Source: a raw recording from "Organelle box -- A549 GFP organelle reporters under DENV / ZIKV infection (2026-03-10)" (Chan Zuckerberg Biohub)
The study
Live human A549 lung adenocarcinoma cells, each well carrying one GFP-tagged organelle marker, were imaged every 6 h in two uninfected wells, one Dengue-virus well and one Zika-virus well. With this marker there are 15 Zika, 16 Dengue and 31 uninfected fields.

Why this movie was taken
It is one of many fields collected to compare organelle markers and cell appearance across conditions; it was not chosen for what it shows. This is well D3, with Zika virus added. Left: GFP-tagged ACTB (actin), spinning-disk maximum projection, which may not span the whole cell depth; gamma 0.7, fixed contrast, brightest parts may saturate. Right: label-free phase reconstructed from brightfield, one plane. Both panels show the same field, 0.353 µm per pixel. There are only four frames, at 0, 6, 12 and 18 h after the first frame; filming began a few hours after virus was added, exact delay and dose not given. No channel shows which cells are infected. Cells may move, divide or detach unseen between frames. Bleaching, drift and focus are uncorrected. Fields of one well may overlap and are not independent replicates.

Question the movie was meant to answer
Do the GFP-actin signal, cell shape or cell number change over 18 h in a Zika-virus-exposed well, and if so, how do they compare with uninfected and Dengue wells?

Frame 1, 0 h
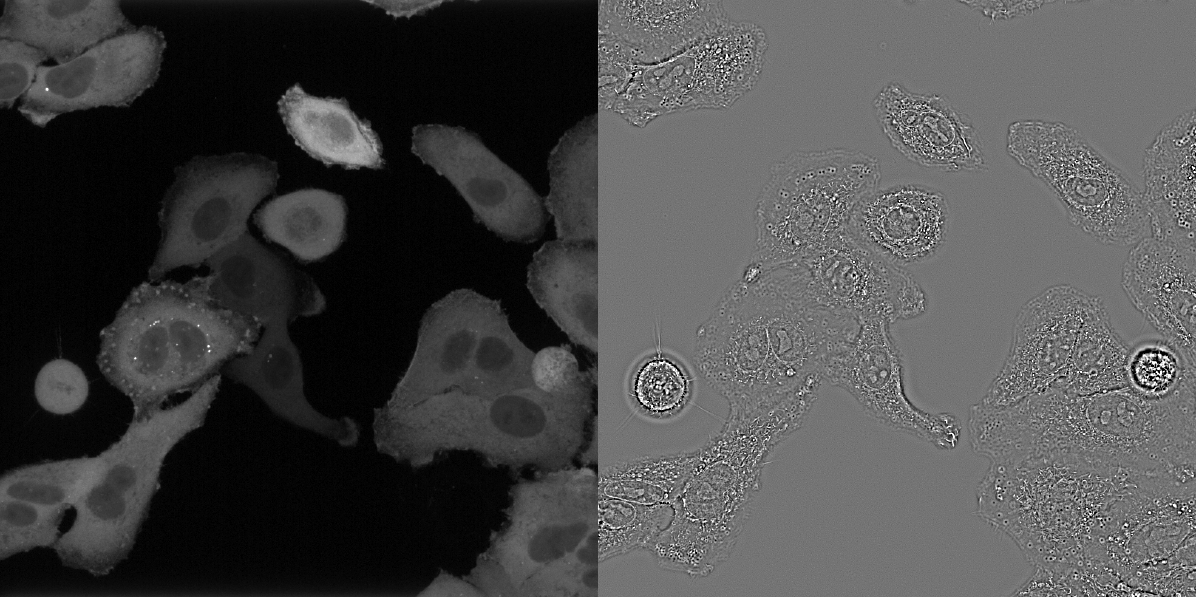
These are A549 lung epithelial cells, whose β-actin cycles between soluble monomers and filaments. Filaments push out lamellipodia, tension the cortex and anchor adhesions. GFP-ACTB reports both pools, so a diffuse glow is largely unpolymerised or unresolved actin, and brightness differences between cells probably reflect expression level and cell thickness. Zika enters by endocytosis and, in other work, replicates on remodelled ER membranes, rearranges the cytoskeleton and can eventually vacuolate and kill cells. The experiment asks whether actin, shape or cell number shifts as infection could progress.

At this point, a few hours after virus addition, the population looks largely healthy: most cells are spread, in loose islands, with smooth cytoplasmic actin, darker nuclei and finely ruffled margins. Stress fibres are hardly resolved. One rounded cell is in mitosis, probably metaphase: actin is excluded from a central bar, the likely chromosome plate, while thin retraction fibres still tether it to the substrate. A second round cell, beside the right-hand island, differs: its GFP-ACTB is coarsely mottled, it is strongly refractile and it shows no chromosome bar, so it is more likely dying or detaching than in metaphase. One cell with two nuclei carries bright GFP-ACTB puncta around them and blunter spots near its edge, possibly actin-coated vesicles, ruffles or tag aggregates. Nothing here identifies infection, and these features could equally occur in uninfected cells.

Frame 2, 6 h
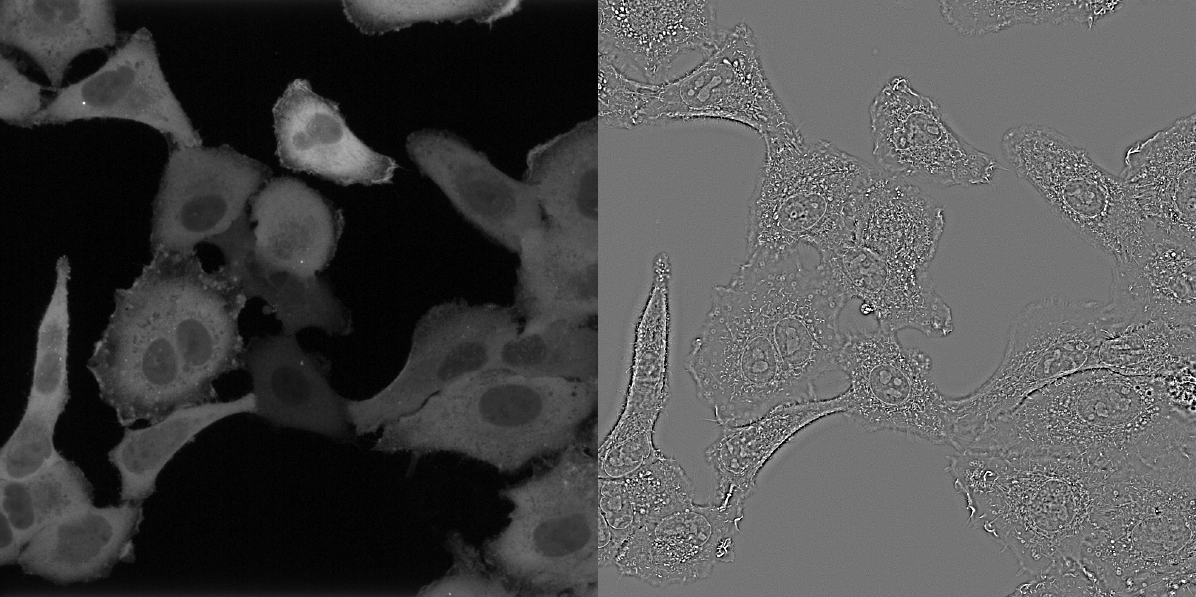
Over these 6 h the cells are mainly spreading, migrating and remodelling contacts, and their actin machinery still works well: the GFP-positive area grows from about 40 to 48% of the field. A cell in the upper-left group has reached the central island, and a cell of the right-hand island now meets the nearer of two dim cells, linking loose clusters into a chain. Tapered processes and concave free edges suggest adhesions at the ends holding against actomyosin tension. The compact cell has spread and now presses against or overlaps the other dim cell.

Where the mitotic cell stood, a slender body now stretches with two nuclei in tandem. Two daughters respreading end to end is the simplest reading, although they cannot be traced across this gap.

The mottled round cell has left its place, and a granular, refractile mass now lies at the outer edge of the same island, probably its remains.

The binucleate cell stays in interphase with a spikier margin, and most of its bright perinuclear puncta have gone while blunter edge spots persist. That makes permanent tag aggregates less likely, although clearance or a focus change is possible. Small actin-poor holes stand out in its cytoplasm, probably vesicles or organelles. They are not specific to Zika, and I see no widespread rounding or loss of cells.

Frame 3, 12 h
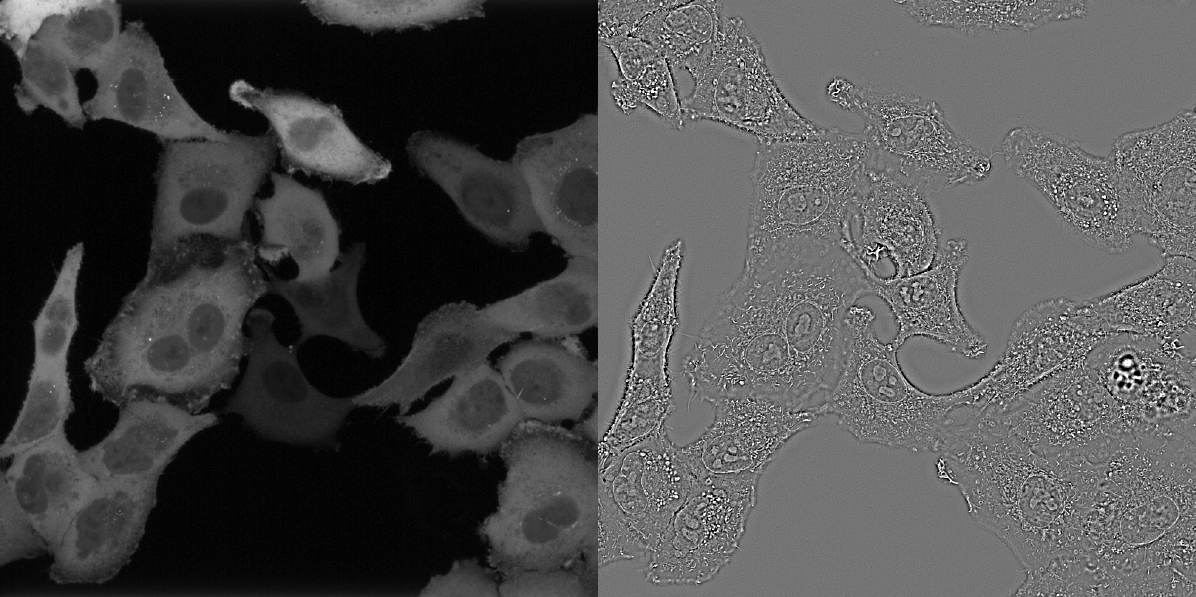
The cells keep moving and remodelling contacts, with no general actin collapse; typical GFP-ACTB brightness within cells is nearly unchanged. A cell far brighter than the rest, probably a high expresser, has entered at the upper-left corner. The brightest of the original cells has drawn out into a spindle with an actin-rich club at one end, either a ruffling protrusion or a retracting tail. The gap between the binucleate cell and its upper neighbour is now bridged by a thin, actin-poor sheet, probably a spreading lamella. The compact cell carries a bright ruffle beside a new gap, and the dim cell touching it has narrowed into several processes.

In the right-hand island, two smaller cells lie where one broad cell was, with an actin-bright rod about 4 µm long at their shared border. Recent division is plausible but untraced, and the rod could be a bridge remnant or a trapped protrusion.

Bright puncta have appeared in the cell above the central island, while the binucleate cell's small holes are less conspicuous, suggesting that such structures come and go.

Two clumps of refractile droplets now overlie one of these smaller cells. With a granular mass at this island's edge 6 h earlier and a mottled round cell there at the start, they are probably the remains of a dead cell. They have no matching droplet-shaped holes in GFP-ACTB, which argues against Zika-induced vacuoles inside the host cell, though the two channels sample depth differently.

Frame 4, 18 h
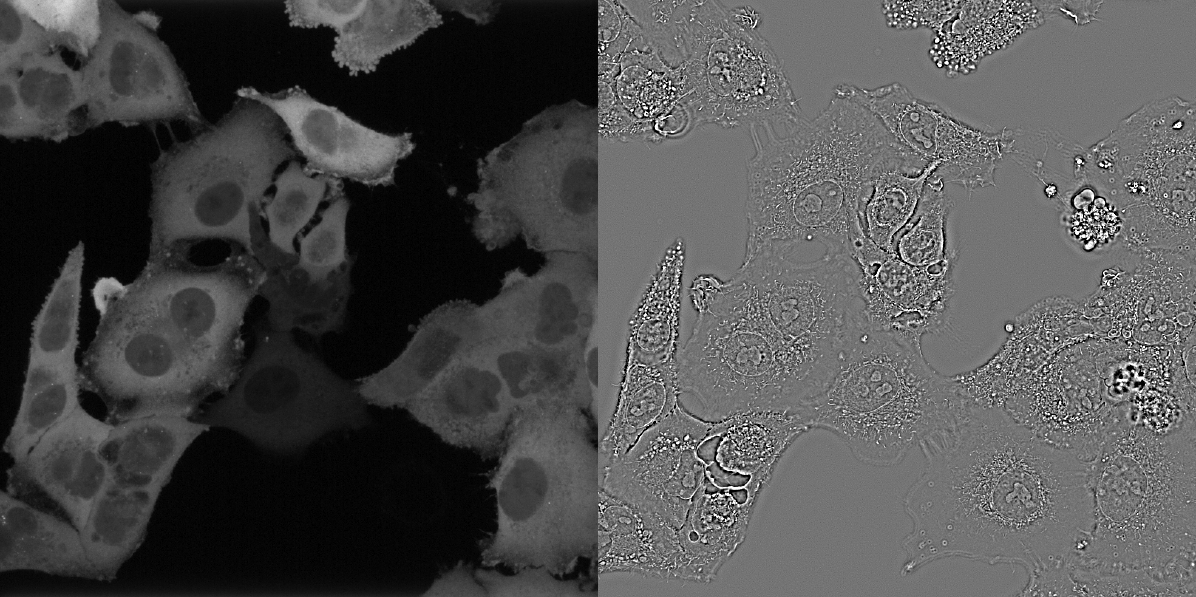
The population is still spreading and moving, now covering about 54% of the field by GFP-ACTB, but the clearest cell damage so far has also appeared. Two small, similarly bright cells have replaced the compact cell, each with one nucleus, so it probably divided unseen. Their facing margins are ragged and ruffled, as in respreading daughters. The sheet bridging the binucleate cell and its upper neighbour has opened an oval hole, while a neighbour above pulls away on thin actin strands. An actin-rich lobe has appeared beside the binucleate cell, either a large ruffle or an attached fragment.

The tapered cell in the upper right has probably died: a clump of refractile vesicles lies in its former place, with thin fibres left along its track. In the lower-left island, sharp-edged pockets, the largest over 10 µm long, lie beside two nuclei; they are poor in GFP-ACTB and outlined in phase, so they are probably real vacuoles or fluid-filled clefts between cells. In the right-hand island, refractile debris sits in the notch of an indented nucleus, so it may be engulfed or pressing on that cell.

At the upper edge, a cell is covered in rounded blebs, which form where membrane detaches from the actin cortex. Similar blebs cover two cells in an uninfected field at 12 h and have mostly smoothed by 18 h, so blebbing alone does not show death or infection.

Elsewhere GFP-ACTB shows no general collapse. One spread cell visible in phase nearly lacks the tag, so GFP alone undercounts cells. Zika injury remains possible, but infection is unmarked.

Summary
A549 cells move and hold together through β-actin turnover: polymerisation extends lamellipodia and ruffles, while actomyosin tension draws in cell edges between adhesions. GFP-ACTB mainly shows a diffuse pool here, so filament architecture is poorly resolved.

At 0 h most cells were spread with finely ruffled margins, one was rounded in mitosis, probably metaphase, and a mottled round cell was probably dying. By 6 h a slender body with two nuclei in tandem lay where the mitotic cell had been, and migrating cells had joined islands through tapered processes. By 12 h contacts were still changing: a thin lamella-like sheet bridged the binucleate cell and its neighbour, and the brightest of the original cells had become a spindle. By 18 h two small cells had replaced the compact cell, probably after division, and the sheet had opened a hole.

Damage was clearest at 18 h, when vesicle-rich remains lay where a tapered cell had been, large actin-poor pockets had opened in the lower-left island and a cell at the upper edge was heavily blebbed. Most other cells stayed spread, without general loss of actin signal.

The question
For this field, GFP-ACTB barely changes: its typical brightness within cells stays within about 5% on the display scale from 0 to 18 h, although focus and bleaching are uncorrected. Cell shape changes throughout, mostly through migration and contact remodelling. GFP-positive area rises from 40 to 54% of the field. Cell number shows no collapse, but probable divisions (0–6, 6–12 and 12–18 h), a probable death (12–18 h) and cells crossing the edges prevent a net count.

A small comparison finds no clear difference in these measures. GFP-positive area also rose in three uninfected fields (36 to 56, 45 to 64 and 45 to 60%), one Dengue field (47 to 61%) and another Zika field (43 to 58%), and typical GFP-ACTB brightness changed little or fell slightly in all. Blebbed cells occur without virus. Large refractile droplet clumps late in the movie, and cells with conspicuous large pockets or vacuoles, were seen in the Zika and Dengue fields and not in these three uninfected ones. So few fields, from one well per virus, cannot make that an effect, and infection is unmarked. In other work, wild-type A549 cultures kept their confluency for six days after low-dose Zika (PMC7349056), and stress-fibre loss in Sertoli cells was partial at 24 h and extensive at 48 h (PMC8379325), so a mild picture here does not exclude infection.

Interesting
1. Some nuclei look lobed or indented, including the brightest original cell at 6 h and right-island cells at 18 h. Zika builds perinuclear factories inside vimentin and microtubule cages (PMC11891074), and in A549 cells these cluster on one side of the nucleus (PMC13288479), so pressure on the nucleus is conceivable. Confidence is low, since lobed nuclei are present at 0 h and in an uninfected field. Nuclear and viral-envelope staining, scored blind against uninfected wells, would test this.

2. Refractile material lies at the edge of the right-hand island at 6 h and over it at 12 and 18 h, near where the mottled round cell sat at 0 h. At 18 h it fits the notch of an indented nucleus, so a neighbour may be carrying or engulfing a dead cell's remains; the link is a guess. Faster z-stacks with a membrane dye and a lysosomal marker would distinguish engulfment from debris on top.

3. The sharp-edged, actin-poor pockets in the lower-left island at 18 h could be ER-derived vacuoles, which Zika can induce before paraptosis-like death (PMC6971992), or clefts between cells. Confidence is low; an ER marker with viral staining would separate them.

4. A nearly GFP-negative spread cell is visible in phase at 18 h, and a similar cell occupies that area in earlier frames. This favours long-standing low expression over infection-induced loss of actin, with moderate confidence. Phalloidin, anti-GFP and viral staining would separate total actin, tag expression and infection.

